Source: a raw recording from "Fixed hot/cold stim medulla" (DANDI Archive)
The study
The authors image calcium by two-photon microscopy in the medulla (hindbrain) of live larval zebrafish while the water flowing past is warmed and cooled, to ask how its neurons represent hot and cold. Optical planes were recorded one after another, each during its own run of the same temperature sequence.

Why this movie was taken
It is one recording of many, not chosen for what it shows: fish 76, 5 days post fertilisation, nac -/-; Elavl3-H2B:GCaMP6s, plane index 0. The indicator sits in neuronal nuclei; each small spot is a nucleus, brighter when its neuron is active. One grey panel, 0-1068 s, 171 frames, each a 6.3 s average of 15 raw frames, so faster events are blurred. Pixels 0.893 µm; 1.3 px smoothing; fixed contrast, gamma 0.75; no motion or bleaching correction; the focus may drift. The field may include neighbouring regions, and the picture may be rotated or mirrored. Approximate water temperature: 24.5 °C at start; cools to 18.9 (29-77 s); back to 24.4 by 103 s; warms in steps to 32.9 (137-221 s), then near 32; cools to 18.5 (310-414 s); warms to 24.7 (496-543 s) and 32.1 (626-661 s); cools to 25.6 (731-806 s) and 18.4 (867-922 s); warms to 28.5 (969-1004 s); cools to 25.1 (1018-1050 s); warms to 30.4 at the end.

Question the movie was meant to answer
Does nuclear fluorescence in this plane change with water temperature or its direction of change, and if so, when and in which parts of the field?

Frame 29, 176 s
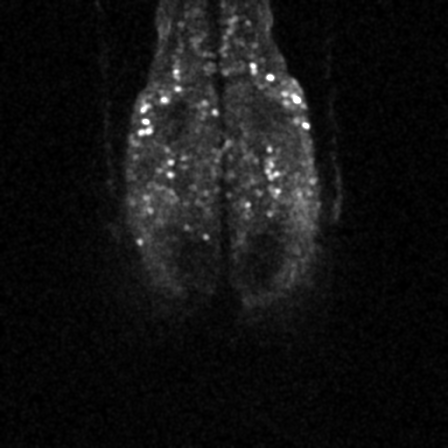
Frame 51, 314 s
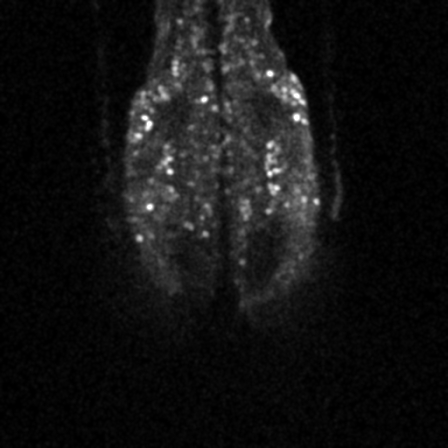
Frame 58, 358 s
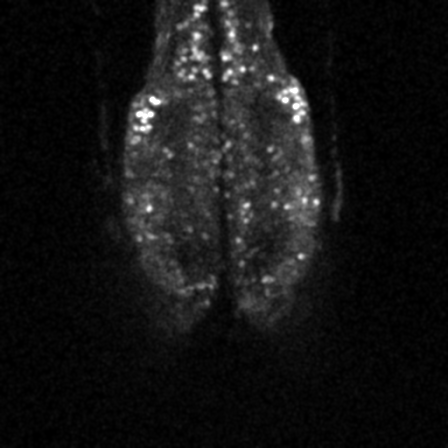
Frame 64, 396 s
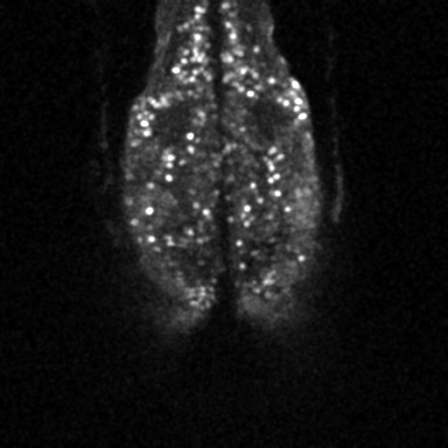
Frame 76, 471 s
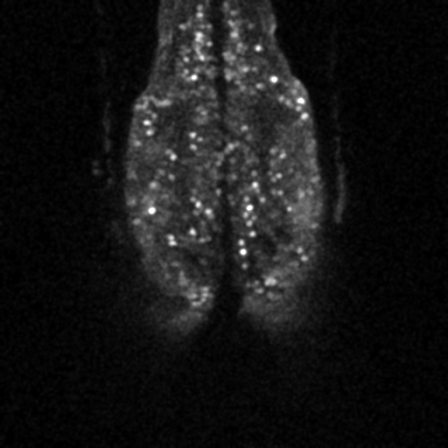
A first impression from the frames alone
Rows active at both thermal extremes and quiet between, as if signalling distance from a comfortable temperature. Seen: both rows are bright in cold (57-88, 396-427, 911 s), bright in heat (214-314, 666-760 s) and weak at intermediate temperatures (119-151, 358, 528-635, 823-880, 1037-1043 s). Inference: these cells may pool hot and cold input into a discomfort signal, or neighbouring hot and cold cells may intermingle in one column. Against this, the rows were bright at 0 s near 24.5 °C and join every shared flare.

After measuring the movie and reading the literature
Hindbrain cells active in both heat and cooling
In one fish larva's hindbrain, about half of the cells in two mirrored rows light up both in hot water and as water cools, but most fade while it is still cold and nearly all also switch on with sudden field-wide flares, so they are not a simple gauge of distance from comfort.

Two tests the claim needs cannot be run: there is no tail record, so swimming cannot be regressed out, and no structural label, so depth cannot be verified. The cause is therefore untested; what follows is what is seen, in one fish.

Two mirrored rows of hindbrain nuclei are bright as cold arrives (0.87, 0.82 of maximum), bright in heat (0.57, 0.55) and dim near 25 °C later on (0.26, 0.27). Per cell, 12 of 12 tracked nuclei respond to cold, 7 of 12 to both heats and 7 of 12 to both; outside the rows only 5 of 195 do both. The row's pattern in heat matches its pattern in cold within one pixel (r 0.65-0.92; other tissue at most 0.48). Enrichment survives background subtraction and other thresholds, but against moved mirrored boxes it is only p = 0.044, and across the whole field there is no clear excess.

The distance-from-comfort reading fails. With water still at 18 °C, 9 of 12 nuclei lose over half their response in both long cold episodes; cold cells elsewhere in the same frames keep 66% against 19% for rows, so focus loss alone is not the reason. A static |T-25| model predicts the other half of the recording with negative correlation, whereas heat level plus cooling rate gives 0.60 and 0.56. Early 24.5 °C was also not quiet (0.57-0.61).

A non-thermal drive is also present. Between 10 and 11 of 12 nuclei jump at four field-wide flares, including one at constant 24.8 °C (559 s) and one before cooling started (25 s); at a fifth, 308 s, only 2 of 12 do. Medullary neurons in this species sustain activity during swimming, so I favour an alerting or locomotor drive as a large contributor (about 50%). Against it, row changes in the second heat do not follow field flares (r 0.03), cold ramps are smooth, and flares raise the model fit only from 0.40 to 0.47.

Averaging 15 raw frames merges single bouts, so 'sustained' heat activity may be repeated bouts. Clipping flattens cold peaks but cannot make them fade. Optical sectioning could blend cells at neighbouring depths.

Repeat is partial: two-sided nuclei number 12 of 378 in fish 72 and 8 of 338 in fish 94, without established rows, and fading in the third cold in only 3 of 12 and 3 of 8. Three other planes were untestable.

The record reports no result and no paper was found. The nearest known case is fly neurons answering heating and cooling; the zebrafish row and its unequal arms remain as new.

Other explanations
1) Thermal convergence in the same cells (heat level plus cooling rate), without movement: about 30%. For: model predicts held-out halves (0.60, 0.56), 7 of 12 nuclei two-sided, pattern match. Against: 10-11 of 12 jump in four flares, one at constant temperature; only two long cold episodes and two heat episodes.
2) Hot and cold cells stacked at different depth: about 12%. For: 5 of 12 row nuclei do not pass in both heats; the right row matches less well between heat and cold (0.65-0.72) than heat to heat (0.93). Against: same constellation within 1 px, null at most 0.48.
3) Static distance from comfort (the first reader's discomfort signal in its simple form): about 4%. Against: fading at constant 18 °C in 9 of 12; negative held-out prediction. An adapting discomfort signal is not excluded and falls under 1 or the best explanation.
4) Focus drift or averaging alone: about 3%. Cold nuclei elsewhere keep 66% (n = 105) while rows keep 19% (n = 17) in the same frames.
5) Direct temperature effect on the indicator: about 1%; it would not be local or two-sided.

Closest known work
Nearest: PMC10624821 (opened, passages): Drosophila second-order TPN-III neurons respond to onset of heating and of cooling, track rate, and feed descending escape pathways; it also cites mammalian cells responding to both. Same: two-sided cells, and an adapting response. Differs: fly, transient both ways; here heat is sustained. Left as new: an enriched, bilateral position in zebrafish medulla and the unequal arms, in one fish.
PMC8687733 (opened, passages): most rat spinal wide-dynamic-range neurons fire to noxious heat and cold (about 43 and 20 °C). Same: convergence. Differs: rat cord, noxious range.
PMC10545542 (opened, passages): medullary V2a reticulospinal neurons have sustained activity during forward swimming in larval zebrafish. Same: region and sustained activity, so it supports the motor explanation. Differs: no temperature; identity of our cells unknown.
PMC6134141 (opened, passages): medial glycinergic hindbrain stripe locked to swimming. Same: rows tied to movement. Differs: medial, visual drive.
PMC13121368 (opened, passages): only cites preoptic neurons acting on deviation from optimal temperature; different region.

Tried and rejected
Static |T-T0| models, T0 22-27 (R2 0.002-0.14; T0 = 25 fails held-out). Focus drift as the sole cause. Neighbour glow as the cause of enrichment (annulus subtraction leaves 9 of 20 v 8 of 195). Field-wide excess of two-sided cells (20 v 15.3; 68 v 64.4; 26 v 27.7): no clear excess. Image smear as a movement record (rho -0.17): too crude. One script failed on syntax and was rerun.

